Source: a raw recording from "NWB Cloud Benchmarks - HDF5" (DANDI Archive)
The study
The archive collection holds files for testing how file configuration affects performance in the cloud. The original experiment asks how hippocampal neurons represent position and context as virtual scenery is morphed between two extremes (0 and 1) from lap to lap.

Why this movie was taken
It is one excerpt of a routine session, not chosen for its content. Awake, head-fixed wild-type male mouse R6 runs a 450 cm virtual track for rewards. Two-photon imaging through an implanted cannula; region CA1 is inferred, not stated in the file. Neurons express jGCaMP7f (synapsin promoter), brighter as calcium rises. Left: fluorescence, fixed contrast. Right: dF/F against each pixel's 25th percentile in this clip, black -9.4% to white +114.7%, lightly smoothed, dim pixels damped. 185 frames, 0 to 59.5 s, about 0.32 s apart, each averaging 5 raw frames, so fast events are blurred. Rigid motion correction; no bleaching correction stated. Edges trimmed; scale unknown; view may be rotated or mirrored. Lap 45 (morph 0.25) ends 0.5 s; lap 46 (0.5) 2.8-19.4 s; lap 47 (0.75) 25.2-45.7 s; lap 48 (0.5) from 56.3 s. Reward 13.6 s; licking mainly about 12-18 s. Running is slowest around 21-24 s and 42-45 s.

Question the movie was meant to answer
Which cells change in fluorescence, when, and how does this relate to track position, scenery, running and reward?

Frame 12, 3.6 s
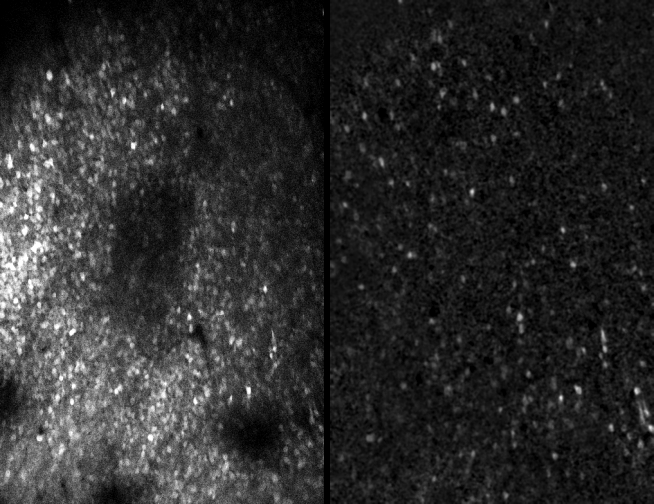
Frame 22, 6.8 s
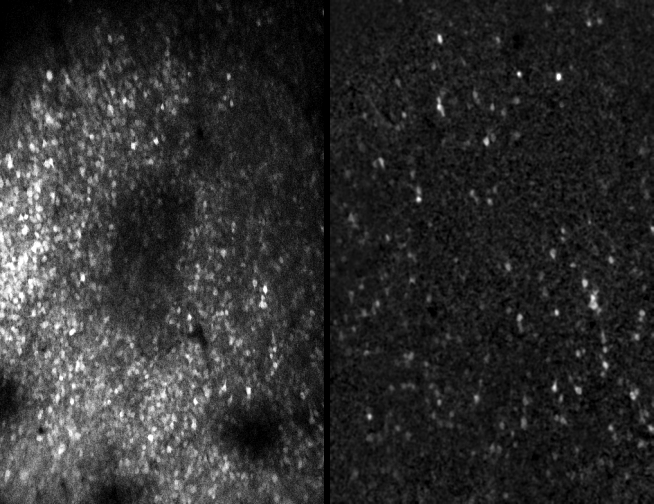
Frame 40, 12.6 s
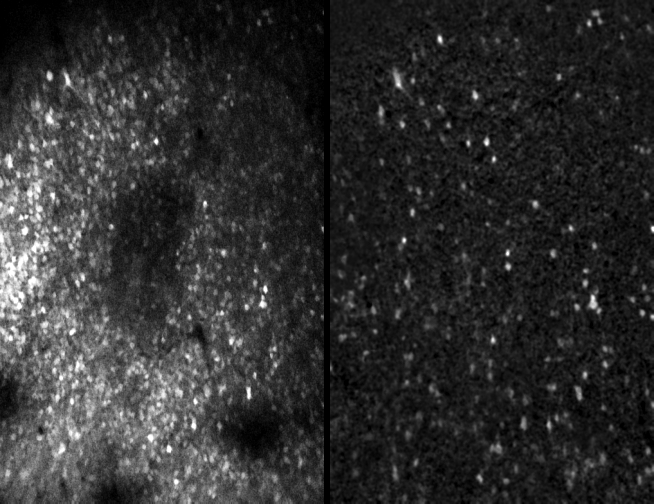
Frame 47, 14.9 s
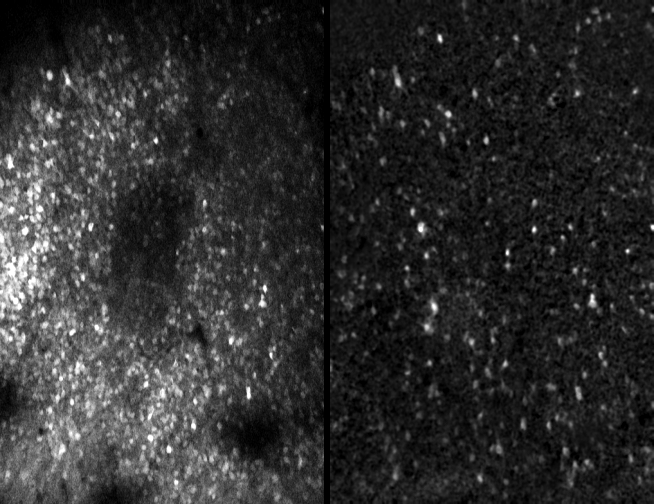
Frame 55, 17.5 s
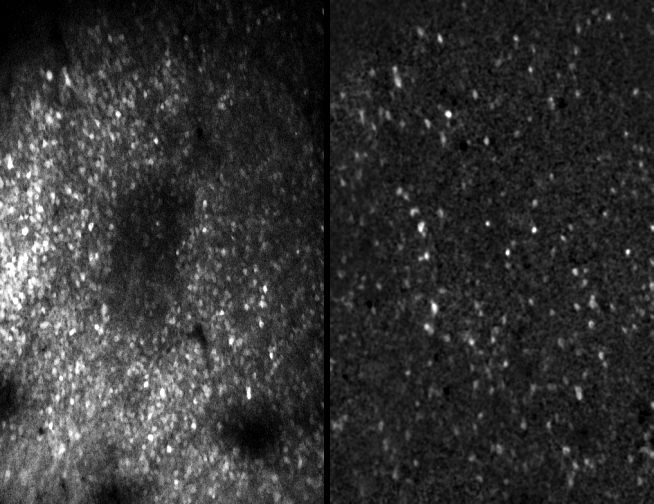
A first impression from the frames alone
Early lap 46 cells return early in lap 48, hardly at all in lap 47. From the notes' measurements: 10 of 27 sites rising in the first 3 s of lap 48 also rose at the start of lap 46 (both morph 0.5), mostly at matching delays. Only 2 rose at the start of lap 47 (morph 0.75). Chance is one to two in each case. Inference: these cells are jointly tuned to start-of-track position and scenery. Alternatives are a different running speed or entry state in lap 47, which followed the slowest stretch of the first half, and different gap lengths.

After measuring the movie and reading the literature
Same scenery brings back the same early cells
Of 37 cell-like spots that brightened as the mouse began one virtual lap, 15 had also done so on an earlier lap with the same scenery but only 5 on the lap in between with different scenery, as context-dependent place cells would be expected to do, although three lap starts cannot show that scenery was the cause.

The decisive test, similarity across all laps by scenery with speed and preceding pause matched, cannot be run on this excerpt; what follows concerns one movie and three lap starts.

When the mouse enters the virtual track, a few dozen cell-like sites brighten within 3 s. Of 37 that do so in lap 48, 15 had also done so in lap 46, with the same scenery (morph 0.5), but only 5 in the intervening lap 47 (morph 0.75); chance is 1.7 and 1.8. No other pair of 3 s windows overlaps more, and 1,000 random shifts never exceeded 5. The pattern holds at four thresholds, after local background subtraction, and in the raw-fluorescence panel (20 against 6). Motion is below about 0.1 pixel. Averaging and baseline choice blur timing but cannot pick the same sites twice. Lap 47 is not empty: it recruits 39 starters. The first reader's observation is therefore confirmed.

'Hardly at all' is slightly strong, because lap 47 overlaps both others somewhat above chance. The difference also depends on where one looks. Over 0-30 cm all three laps are equally alike (r 0.31-0.42); beyond it laps 46 and 48 stay matched (0.37-0.48) while lap 47 falls to 0.03-0.25. Two results count against a simple reading. In the first ~80 cm, where mean speed is similar, 8 of 23 lap-46 risers and 5 of 15 lap-47 risers recur in lap 48, which is no clear difference, although the 30-80 cm population correlation does differ (0.48 against 0.15). And vectors of fluorescence level, or ranks of rises, separate the laps poorly.

The ordinary account is CA1 coding of place jointly with context. Elapsed time and gap length predict the wrong pair. The strongest rival is entry state: the mouse had nearly stopped before lap 47, and CA1 maps carry entry history (PMC7296021), though there most strongly near the entry, unlike here. Slower running later in lap 47 and spontaneous lap-to-lap variation also remain possible; excerpting leaves just one differing lap. I put scenery as main cause at about 0.6, an inference. What is seen is which sites recur; the cause is untested.

The record reports no neural result. The probable source, PMC8893323, could not be opened, but its title and task make this its central subject. The nearest paper I opened is PMC9065029, on CA1 across geometric morphs. What remains new is a single-lap instance, so interest is low.

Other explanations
1. Entry state (about 0.2): the mouse was nearly still at 21-24 s, before lap 47, but moving at 36-38 cm/s before laps 46 and 48. For: recent entryway changes CA1 maps (PMC7296021). Against: that CA1 effect was largest near the entry; here 0-30 cm does not differ and the difference follows. Not excluded.
2. Lap-to-lap variability or map switching unrelated to scenery (about 0.1): one differing lap cannot exclude it. Against general unreliability: lap-end ensembles recur across sceneries (45-47: 10 versus 1.3; 45-46: 9 versus 1.6; 46-47: 7 versus 2.1).
3. Running speed (about 0.1): lap 47 slows to about 27 cm/s after ~83 cm, and the difference in site counts largely comes from the part after ~80 cm. Against: the 30-80 cm population correlation still differs.
4. Artefact (below 0.02). Projection or averaging: five-frame averaging and the 25th-percentile baseline blur timing but cannot choose the same sites on two laps; the pattern survives in the raw-fluorescence panel and after local background subtraction. Excerpting: could make the single odd lap unrepresentative, which is rival 2. Three or four of the 15 sites were already raised before lap 47, some equally before 46 or 48.
5. Chance: negligible for the overlap itself.

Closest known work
Nearest opened: PMC9065029 (Keinath 2022, passages). Same: CA1 calcium imaging, context in a morph series represented by heterogeneous tuning changes. Differs: freely moving mice, geometric morphs, one environment a day. Left as new: only this single-lap instance with visual morphs in VR.
PMC8893323 (Plitt and Giocomo 2021): not open; probable source, same task; likely contains the session-wide version.
PMC7296021 (Keinath 2020, opened): CA1 maps depend on most recent entryway, strongest near entry; basis of the entry-state rival.
PMC7282808 (Sanders 2020, passages): reviews morph experiments as hidden-state inference; theory.
PMC10120768 and PMC13092332 (passages): global and rate remapping of CA1 on head-fixed VR tracks; discrete changes of environment.
PMC12840010 (passages): remapping depends on the relevance of context.

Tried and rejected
Measurements that are weak or against: fluorescence-level vectors over 20-119 cm separate the pairs poorly (0.16 for 46-48, 0.14 for 47-48, 0.08 for 46-47), and rank correlations of rises barely differ (0.37, 0.27, 0.36 in the same order). Among the 80 largest risers per lap, 46-47 share 26 against 33 for 46-48 and 14 for 47-48 (chance 8). Counts over 0-80 cm do not separate the laps. Laps 46 and 47 share a weak common map over the whole lap (diagonal 0.135, off-diagonal 0.007).
Other windows: the best match of lap 47 to the 46 and 48 starts is 4 and 5 cells. Rises in the 1.5 s before the start line do not recur between 46 and 48 (0; 0.55 expected). An odd/even lap idea was dropped because lap 46's end matches 45 and 47 too.

